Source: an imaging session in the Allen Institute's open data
# Visual cortex behind an obscured eye: direction fades, light gets through, and a few cells gain

Nineteen minutes into a long display of moving dots, this mouse suddenly narrowed its eye. Eight minutes later its pupil vanished from the eye camera, and it stayed hidden for most of the next 18 minutes. Then, after a bout of fidgeting, the pupil came back. The dots ran unchanged throughout, so the same 223 cortical neurons were recorded before, during and after an unplanned interruption of their input.

The cortex did more than turn down. The cells in primary visual cortex that had followed the dots dropped to about a twentieth of their activity, and the direction of motion could no longer be read from the cortex unless the mouse moved. Yet light kept getting through. A few nearly silent cells became regular responders, and a small patch of dots became a better stimulus than a whole screen of them. These results come from one session in one mouse, and what covered the pupil is unknown.

## The circuit and the experiment

Primary visual cortex (V1) receives the retinal image through the thalamus. Excitatory neurons in its layer 2/3 each respond to a small part of that image, and they pass their signals to a ring of higher areas. Three of those were recorded along with V1: the lateromedial (LM), posteromedial (PM) and rostrolateral (RL) areas.

The mouse was a female, four and a half months old, whose excitatory neurons made the calcium indicator GCaMP6f. It was head-fixed, free to turn a running disc (the wheel), and had no task. Two-photon imaging at about 11 frames per second yielded 115 active cells in V1, 49 in LM, 30 in PM and 29 in RL, all 217 to 239 micrometres deep. Four shallower planes held no usable cells. "Activity" below means the summed size of calcium transients that stood clear of the surrounding tissue's glow, scaled so that each cell's session average is 1. It reflects bursts better than single spikes. Unless movement is mentioned, activity levels refer to a still mouse.

The session began with receptive-field mapping, then two minutes each of drifting gratings, grey screen and black screen. There followed 2,024 one-second presentations of bright moving dots on black, half a second apart. The dots filled a small central disc, or the whole screen, or both with centre and surround moving in different directions. "Whole screen" below covers the last two cases. Within each region, either all the dots or 60% of them moved together, apart from a few trials of purely random motion.

With the eye open, whole-screen dots excited 74 of the V1 cells (64%), 16 in LM, 10 in PM and only one in RL. Responses were sparse: a typical dot-driven V1 cell gave a clear transient on 6% of presentations. Cells reached half their peak after a median of 0.25 seconds, with most between 0.1 and 0.6 seconds. Early cells stayed early on separate trials, but no area measurably led the others.

## 1. The dot-driven cells fell almost silent, then recovered

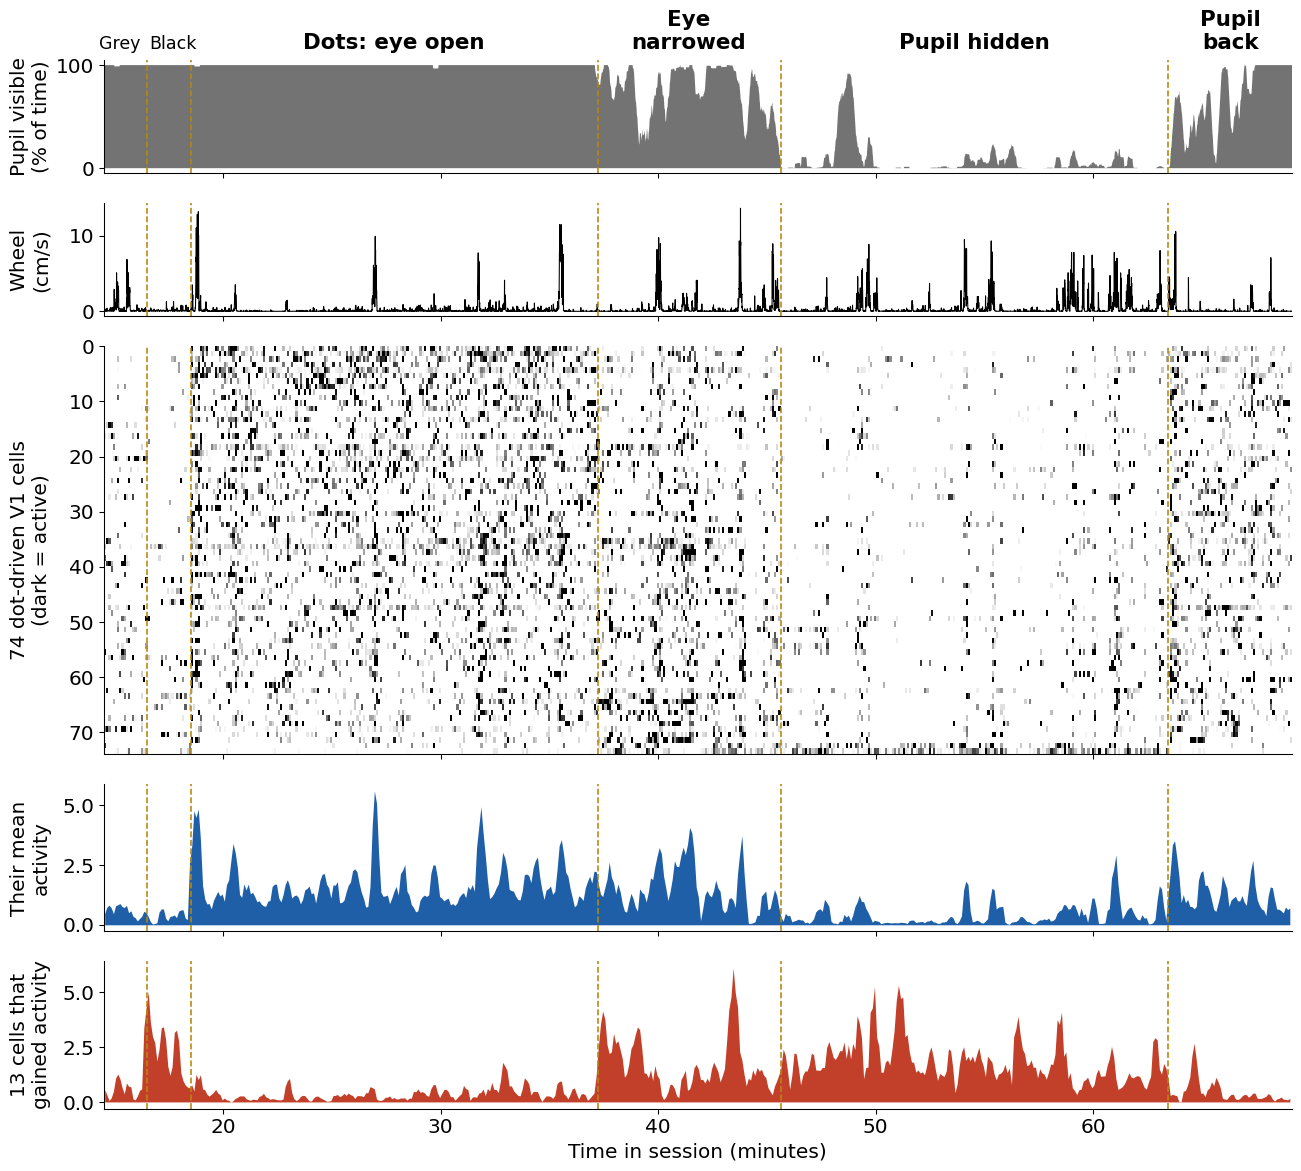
The figure follows the eye, the wheel and the cells through the last 55 minutes. At minute 37 the gap between the eyelids shrank by about 40% within a few seconds. The pupil had been visible more than 99% of the time. It was visible 77% of the time over the next eight minutes and 8% of the time in the 18 minutes after that. In the final six minutes it was visible 69% of the time.

V1's dot responses followed the same course. Take 64 dot-driven cells identified on half of the open-eye trials, with the other half as the standard. Their activity during the dots fell to 66% with the eye narrowed and to 5% with the pupil hidden. All but one of them declined. Other ways of measuring the calcium signal put the remainder between 1% and 18%. When the pupil reappeared, they came back to 59%, although the lids stayed narrow. Ten such cells in LM fell to 14% and then largely recovered. Seven in PM fell to 31% and recovered only to 43%.

V1's total activity held steady while the eye was merely narrowed, but with the pupil hidden it lost more than any other area. Across all cells, V1 kept 19% of its open-eye activity, LM 42%, PM 82% and RL 95%. RL had barely responded to the dots in the first place. PM's total concealed an exchange: a few cells became much more active, while the rest kept only about a third of their activity.

An obstruction at the eye explains this best. Adaptation fits poorly, because responses had not declined over the first 19 minutes and they returned while the dots continued. Loss of focus fits poorly too. The V1 and LM cells did fade against their background by 20 to 30%, which may have limited their recovery, but they were faintest at the end, when their responses returned. Nor was the mouse simply asleep: it moved during 13% of the hidden period, against 5% before. Drowsiness between movements may still have contributed. The match with the camera was also imperfect. V1 went quiet over a minute before the pupil was fully lost, and a brief reappearance near minute 49 restored little.

The lids' outline was often wider while the pupil was hidden than after it returned. My guess is therefore that a cloudy secretion covered the eye and was groomed away, though a closed lid that confused the tracking is also possible.

## 2. Direction faded while a coarse light signal survived

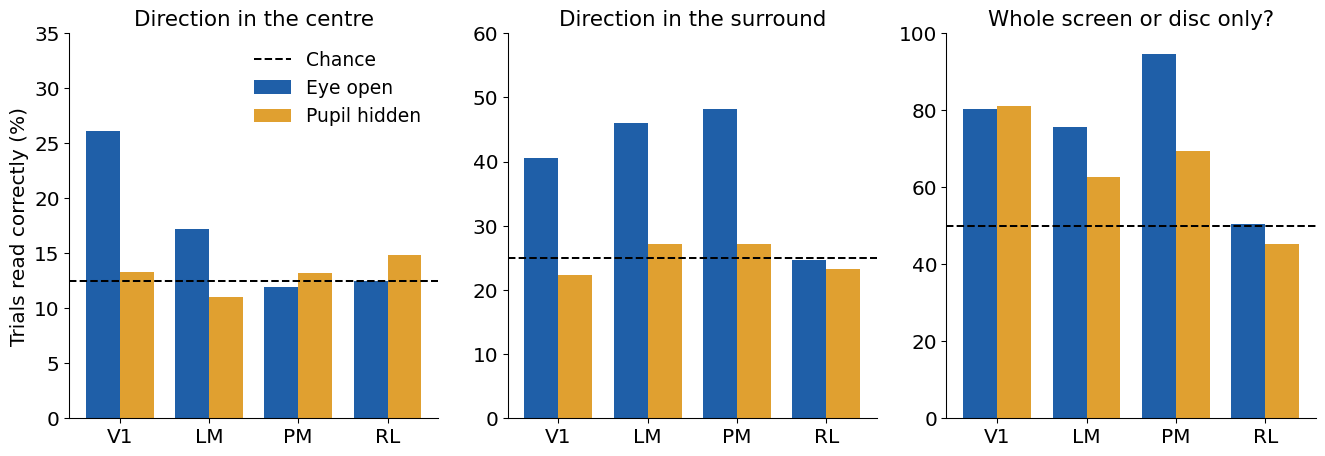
The bars show how often the stimulus on a single, previously unseen trial could be identified from each area's cells. With the eye open, the areas reported different parts of the scene. V1 reported the direction in the central disc on 26% of trials, where chance is 12.5%. LM managed 17% and PM was at chance. For the surround, where chance is 25%, V1 lost its lead: it reached 41%, LM 46% and PM 48%. Seventeen V1 cells were tuned to the centre's direction and seven to the surround's. In PM, none followed the centre and six followed the surround.

PM is known to respond more strongly than V1 to coherent dot motion (Sit and Goard, 2020). Here, however, position may be enough to explain its bias. The imaged parts of V1 and LM looked within about 10 degrees of the screen's centre, whereas the part of PM looked 30 to 40 degrees to the side. The RL site had no detectable receptive field on the mapped part of the screen. Whether V1 cells preferred opposing motion is unsettled. The 17 centre-tuned cells responded 23% more when the surround moved roughly against the centre than roughly with it, but the difference was not reliable across ways of measuring it.

Over the hidden period as a whole, direction fell to about chance in every area, with brief exceptions during movement (section 5). All cells together had identified the surround's direction on 55% of trials and now did so on 26%. The code itself was intact. When the pupil returned, the patterns from the open-eye period again gave the right surround direction on 52% of trials.

Meanwhile V1 could still tell a screenful of dots from the disc alone, on 81% of trials against 80% before, though by a new pattern of activity. LM fell from 76% to 63% and PM from 95% to 69%. Stray screen light entering the microscope is an unlikely source, since RL received it too and stayed at chance. Some light may have arrived through the other eye, which was not filmed.

A diffuser would produce this pattern. Direction requires comparing nearby points on the retina over time, and blur removes their differences while preserving the overall amount of light. Human imaging offers a loose parallel: V1 still responds to flicker through closed eyelids, while the areas beyond it respond much less (Cicero and colleagues, 2024).

## 3. A few cells became more active with the pupil hidden

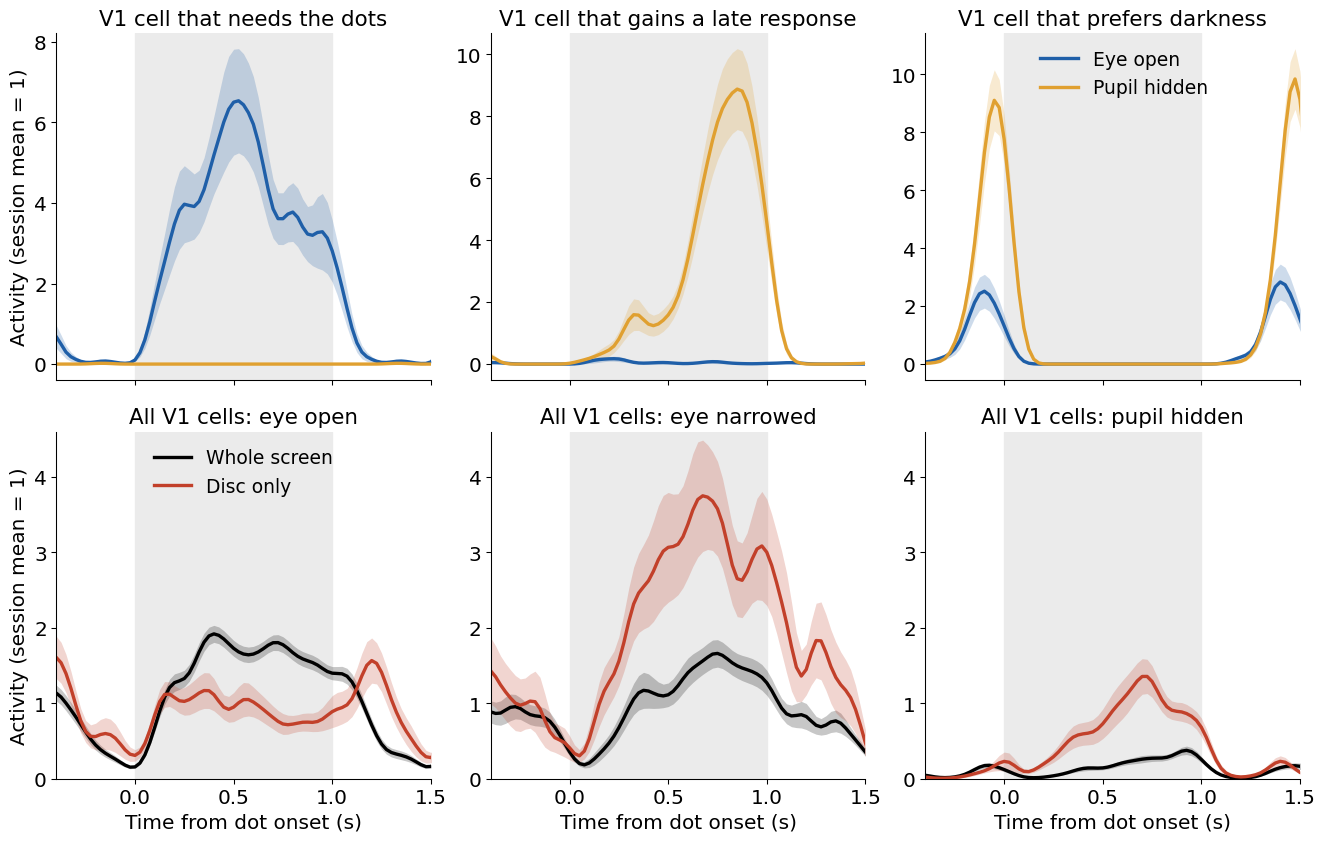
The upper panels show three V1 cells, with shading marking the second of dots. The first is an example of the majority, which lost their responses. The other two belong to a minority that gained. In all, 105 cells became significantly less active with the pupil hidden, and 13 became more active: five in V1, two in LM and six in PM. The median gain among the 13 was sixfold. Twelve had already risen when the eye first narrowed, and twelve subsided when the pupil returned. Their combined activity is the red trace in the first figure.

Three of the V1 cells fired while the screen was bright. The clearest had responded on 3% of presentations with the eye open and now responded on 35%. All three were slow, reaching half their peak at 0.35 to 0.65 seconds, compared with the usual 0.25.

Another V1 cell and both LM cells fired in the black gaps and stopped when the light returned. The V1 cell was active in 30% of gaps, up from 6%. It had also been strongly active during the two minutes of black screen, long before the eye narrowed, so its preference for darkness was already there.

The gainers were not, as a group, cells that like the dark. Only three of the 13 had been strongly active on the black screen, and those three account for the early hump in the red trace. The rest seem to have needed light without pattern, or some other change that came with the obstruction.

One plausible mechanism is release from inhibition. A sharp, moving pattern drives many excitatory cells, which recruit shared inhibitory neurons. When that drive goes, weak inputs that carry overall brightness could bring a few cells to threshold. Alternatively, the retina may simply send a different signal when the light is diffuse. No inhibitory cells or incoming fibres were recorded, so both remain guesses.

## 4. V1 reversed its preference from large to small

The lower panels of the same figure show the most surprising change. With the eye open, the disc alone evoked 0.6 times as much V1 activity as the whole screen. With the eye narrowed the ratio was 2.3, and with the pupil hidden it was 4.0 (95% interval 2.8 to 5.7). After the pupil returned it was 1.2.

During the narrowed period the disc actually evoked nearly three times as much activity as it had through the open eye. With the pupil hidden, it evoked about 70% of its open-eye activity, while the whole screen evoked only about a tenth. Twelve V1 cells then significantly preferred the disc and none preferred the whole screen. The reversal held in each quarter of that period, but only in the still mouse: during movement the two stimuli were about equally effective. Its size is less certain than its sign: the ratio was 2.5 without the five strongest contributors, and 2.2 when the smallest calcium events were counted.

This was more than the old disc response surviving. A cell's activity during the disc with the eye open did not predict its activity with the pupil hidden (correlation −0.03). The new response also built slowly, peaking about 0.7 seconds after onset.

A plausible explanation is that V1 responds to differences across space. Seen through a diffuser, a screenful of dots becomes an even glow. A lone disc on black remains a blurred bright spot, close to where these cells were looking. Blur may even enlarge it to cover more of their receptive fields. The pupil could add to the effect: while it was visible, it widened by 21% during a disc presentation and narrowed by 11% during a whole-screen one. On this reading, what looks like a large increase in cortical surround suppression began in the optics of the eye.

## 5. Movement revealed a response to the dots' disappearance and restored some direction

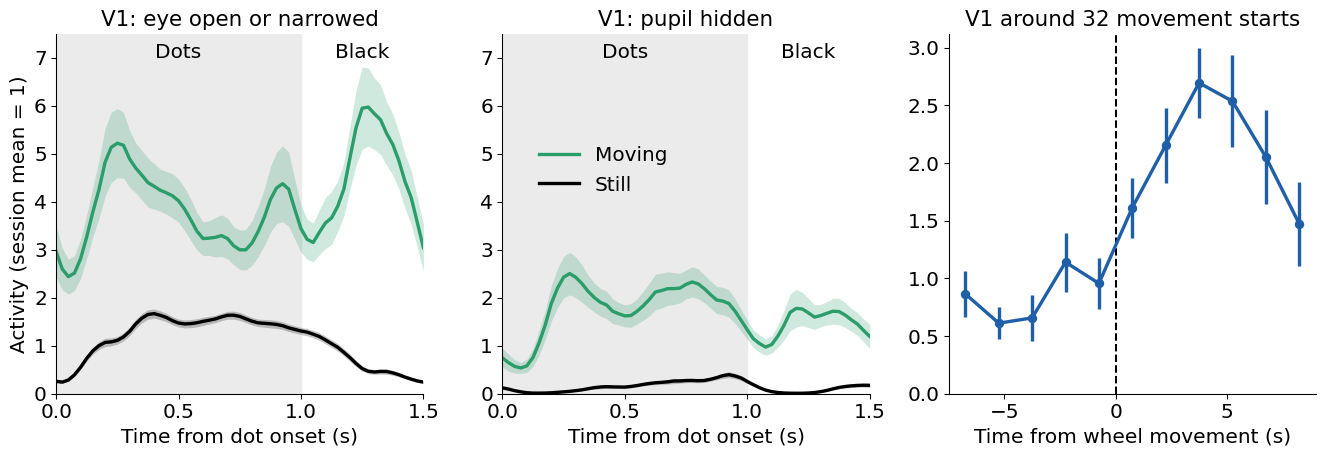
The mouse moved for only 8% of the session, in 46 bouts that typically lasted seven seconds and peaked at 5 centimetres per second. Many were back-and-forth rocking rather than running. Their effect was nevertheless large. Outside the hidden period, movement raised the activity of 48 of the 115 V1 cells and lowered none. It raised 17 LM cells and lowered one. PM was more divided, with nine raised and five lowered.

Movement also changed when V1 fired. In the still mouse, activity lasted as long as the whole-screen dots and then died away. In the moving mouse, it was 2.8 times higher during the dots but about ten times higher in the black gap that followed. A new peak appeared a quarter of a second after the dots vanished, as large as the peak at their onset. The gap gained more than the dots in 13 of 15 bouts. The cells most active during the dots were no more likely than others to be active in the gap, so this was not a lingering dot response. Its locking to the screen argues against brain motion.

With the pupil hidden, movement lifted V1's activity during the dots five- to tenfold, depending on the measure. That brought it to about the level of a still mouse with an open eye. Some information came back with it. On the roughly 70 moving trials available, the open-eye patterns of all areas together gave the right surround direction about 40% of the time (38 to 47%, depending on the measure). On still trials they stayed at the chance level of 25%. Arousal may have amplified a faint remaining signal, or movement may have partly uncovered the eye. The camera caught at least a glimpse of the pupil on three quarters of these moving trials, against a quarter of the still ones.

Most of V1's rise came after movement began. Across 32 starts from rest, it rose slightly but not reliably in the preceding three seconds. It peaked about four seconds after the wheel began to turn.

Locomotion is known to amplify visual responses in mouse V1 (Niell and Stryker, 2010), and its effect on excitatory cells depends on visual input (Pakan and colleagues, 2016). The peak after the dots vanished suggests that an input signalling dimming normally stays below threshold, and that arousal lifts it over. The eye may share the credit. The pupil was 1.8 times wider during movement, which would admit about three times as much light and enlarge every step in brightness.

## 6. Full-screen gratings quieted V1 while exciting a few LM cells

V1 had been nearly silent once before, with the eye wide open. During the two minutes of high-contrast drifting gratings, its activity was 0.15, about a third of its level on a plain grey screen. LM did the opposite, rising two- to fourfold to 1.58, largely because of a handful of cells. PM and RL showed no reliable change. Of the 115 V1 cells, 73 gave no clear transient in any of the 80 grating presentations, though about half were also silent on grey. Only about 20 were silent across an equal number of dot presentations.

Large gratings are known to recruit somatostatin interneurons, which suppress layer 2/3 excitatory cells in mouse V1 (Adesnik and colleagues, 2012). Scattered dots may engage that circuit less. The LM cells could have been driven by V1 cells outside the imaged patch, or by the thalamus. The comparison rests on single short blocks and one kind of grating, and the dots differed from the gratings in brightness as well as pattern.

## What this adds up to

In this mouse, layer 2/3 depended on the state of the eye and of the animal as much as on the screen. The imaged V1 cells were almost silent in front of a clearly visible grating. They were almost silent again behind a hidden pupil, until movement roused them and part of the cortex's direction signal returned. V1's strongest responders, and even its preferred stimulus size, changed with the state of the eye and then largely changed back.

The direction code came through the 18-minute interruption in working order. Alongside it lay slower responses to brightness and darkness, which were barely visible while the eye was open and the mouse was still. That blur is what exposed them is the most economical reading. Placing a diffuser over a healthy eye would test it.

